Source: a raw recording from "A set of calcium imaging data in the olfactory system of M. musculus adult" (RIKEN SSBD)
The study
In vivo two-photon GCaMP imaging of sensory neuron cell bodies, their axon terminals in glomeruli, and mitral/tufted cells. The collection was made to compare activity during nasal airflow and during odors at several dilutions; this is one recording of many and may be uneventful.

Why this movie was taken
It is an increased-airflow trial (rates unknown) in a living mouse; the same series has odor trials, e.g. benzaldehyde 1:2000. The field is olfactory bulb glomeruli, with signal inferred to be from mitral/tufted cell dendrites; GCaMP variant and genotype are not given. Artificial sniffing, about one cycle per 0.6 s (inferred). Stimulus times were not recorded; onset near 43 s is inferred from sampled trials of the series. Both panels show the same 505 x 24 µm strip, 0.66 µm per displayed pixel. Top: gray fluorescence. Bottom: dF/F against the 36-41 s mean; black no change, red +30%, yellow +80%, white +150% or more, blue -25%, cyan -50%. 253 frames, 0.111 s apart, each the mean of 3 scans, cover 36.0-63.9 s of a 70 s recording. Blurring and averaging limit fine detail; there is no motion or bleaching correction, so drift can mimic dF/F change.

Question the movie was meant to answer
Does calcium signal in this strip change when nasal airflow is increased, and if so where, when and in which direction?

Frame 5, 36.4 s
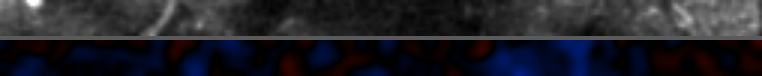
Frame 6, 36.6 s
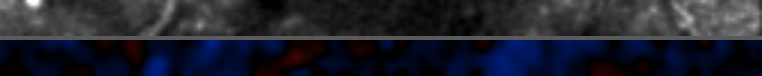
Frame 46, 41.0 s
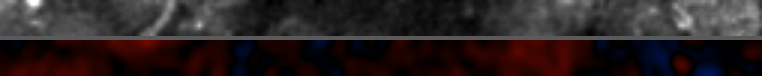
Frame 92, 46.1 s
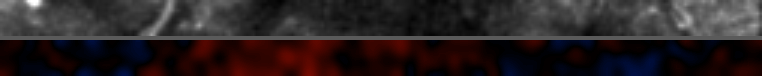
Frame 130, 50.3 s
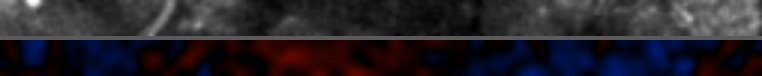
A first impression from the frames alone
Neighbouring tuft groups use different gain rules for the same airflow step: additive in one, swing-enhancing in the other. Seen: both groups reach about +24%, but the first glomerulus keeps its swing while the second group's sniff swing nearly doubles and stays above baseline after its mean has fallen. Inference: airflow input may be added in one glomerulus and multiplied in another, because of different receptor mechanosensitivity, mitral/tufted mix or inhibition. The second group starts with a smaller swing, so a ceiling or noise effect could contribute.

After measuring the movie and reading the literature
Two glomeruli react differently to stronger airflow
In one trial thought to raise nasal airflow in one mouse, two nearby patches of the smell centre brightened about equally, but sniff-by-sniff swings briefly rose to nearly twice their size in one and only about a tenth in the other.

This rests on one trial: no repeat airflow trial was available, the flow step was not recorded, and additive and multiplicative rules cannot be separated with one step. The first reader's claim that the left swing stays raised after its mean falls failed: none of 15 later sniffs exceeds the baseline maximum.

What is seen is a brief difference between two domains with similar average brightening. From 44 to 46.6 s the right-hand glomerulus (x 490-585) rises 31% and the left tufts (x 180-250) 27%, while the sniff swing rises 1.11+-0.04-fold and 1.86+-0.18-fold. On the left, 3 of 5 sniffs exceed all 11 baseline sniffs; the first is largest and the gain falls in later windows. On the right, 2 of 5 exceed all 12. A simulated additive step, with the same 3-scan averaging, reaches the left gain in 0 of 2000 runs and the right in 35. So averaging and the onset transient do not explain the left, and the right is not purely additive. The gain ratio, 1.68, exceeds all 16 non-overlapping windows away from onset (maximum 1.29). It survives vertical thirds and neighbour subtraction. Lateral movement is small; axial movement is untested.

A ceiling on the right is unlikely: with benzaldehyde it reaches +66% and its swing grows 1.20-fold. With odor the left mean rises 29% without a clear swing increase (0.97+-0.18), but this control is weak: the left group's halves disagree, and it becomes erratic after subtracting the responding centre.

The best explanation, an inference, is that airflow sensitivity differs and the right glomerulus is already near full swing at low flow. Four other weakly driven regions also exceed their own baseline windows, with wide errors, but x 600-660 does not (x0.64). Receptor, cell mixture and inhibition are untested.

Nearest known result opened: PMC12506969, which says, citing Iwata 2017 and another paper, that more airflow raised amplitude in several glomeruli without changing phase. Iwata 2017, the probable source, could not be opened. Right timing fits (0+-4 ms). The left peaks 34+-9 ms later, outside its baseline range, a possible exception in one trial. What may be new is unequal swing gain at equal mean rise; otherwise this is a further example of glomerulus-specific airflow responses.

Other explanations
1. Different input rules (additive versus multiplicative) from receptor, mitral/tufted mix or inhibition, about 12%. For: LT's swing rises with airflow but not clearly with a similar odor-evoked mean. Against: RT's gain also exceeds an additive simulation in 35 of 2000 runs, so neither domain is cleanly one rule. Needed tests - several flow rates, repeats, sensory terminals - cannot be run here.
2. Indicator nonlinearity or ceiling as main cause, about 8%. Against: RT reaches +66% with odor versus +54% with airflow and its swing rises x1.20. Weakness: LT halves disagree in the odor trial (x 180-210 x0.72, x 215-250 x1.44).
3. One-off event or noise in a small baseline swing, about 10%. Against: 3 of 5 sniffs above all 11 baseline sniffs. For: 1 trial; the first sniff (2.88) is the largest and the gain falls as the window moves later.
4. Onset transient leaking into the fit, about 3%. Against: additive simulation 0 of 2000.
5. Motion or focus, about 5%. Left sniff-locked lateral movement 0.05+-0.04 px early; slow x drift of 1.2 px comes late. Axial motion cannot be excluded.
6. Out-of-focus spread, about 4%. Against: subtraction tests.
7. Odor carried by faster flow, about 3%. The strongest benzaldehyde domain does not rise with airflow (+2%); other odors not excluded.

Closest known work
Nearest opened: PMC12506969. Same: states that more airflow raises response amplitude in several glomeruli, phase unchanged, and that oscillations are glomerulus-specific. Differs: quoted from others; its own imaging is of inhibitory interneurons. Left as possibly new: equal mean rise with unequal swing gain in two domains of one trial, and a small delay in one.
Iwata et al. 2017: not opened, not in the open collection; probable source.
PMC13116878 (opened): airflow responses in about 50% of glomeruli with varying amplitude, cited from others; own data are basal levels in awake mice.
PMC8059884 (opened): inhalation-coupled versus tonic glutamate drive differs by glomerulus, and coupling falls with concentration; odor, not airflow.
PMC3027679 (opened): rat units and LFP under changed flow; slow LFP without odor did not change; no glomerular imaging.
PMC7378796 (opened): sniff-locking; no flow step.
PMC6596515 (Wu 2017): not in the open collection.
PMC6597857: search result only, not opened.

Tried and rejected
Could the processing produce it? Three-scan averaging is the same for both domains at one sniff rate and is included in the additive simulation, which does not reproduce LT's gain. Gray smoothing is common to both; no whole-ROI clipping: at most 0.002% of pixels white and, in these two domains, 0.21% black (main LT). The narrow strip and excerpt hide axial motion and any earlier or repeat events; this is not excluded.
Colour-map decoding as main measure: agrees with gray but diluted by detector offset. Single-cycle min-max: noise-biased, used as check. First registration call failed, redone in a check. Slow drift, bleed from RT, neighbour subtraction, thirds, detrending order: none removes the early difference. Persistent gain: rejected, 0 of 15 later sniffs.
Against the reading: x 600-660 shows no rise (0.64); left area x 60-130 has no reliable baseline swing, so its ratio (3.39, baseline maximum 3.22) is uninformative; RT is not purely additive; LT's odor control depends on sub-area, reaches x1.22 without the first sniff and becomes erratic (0.38-0.83) after centre subtraction.

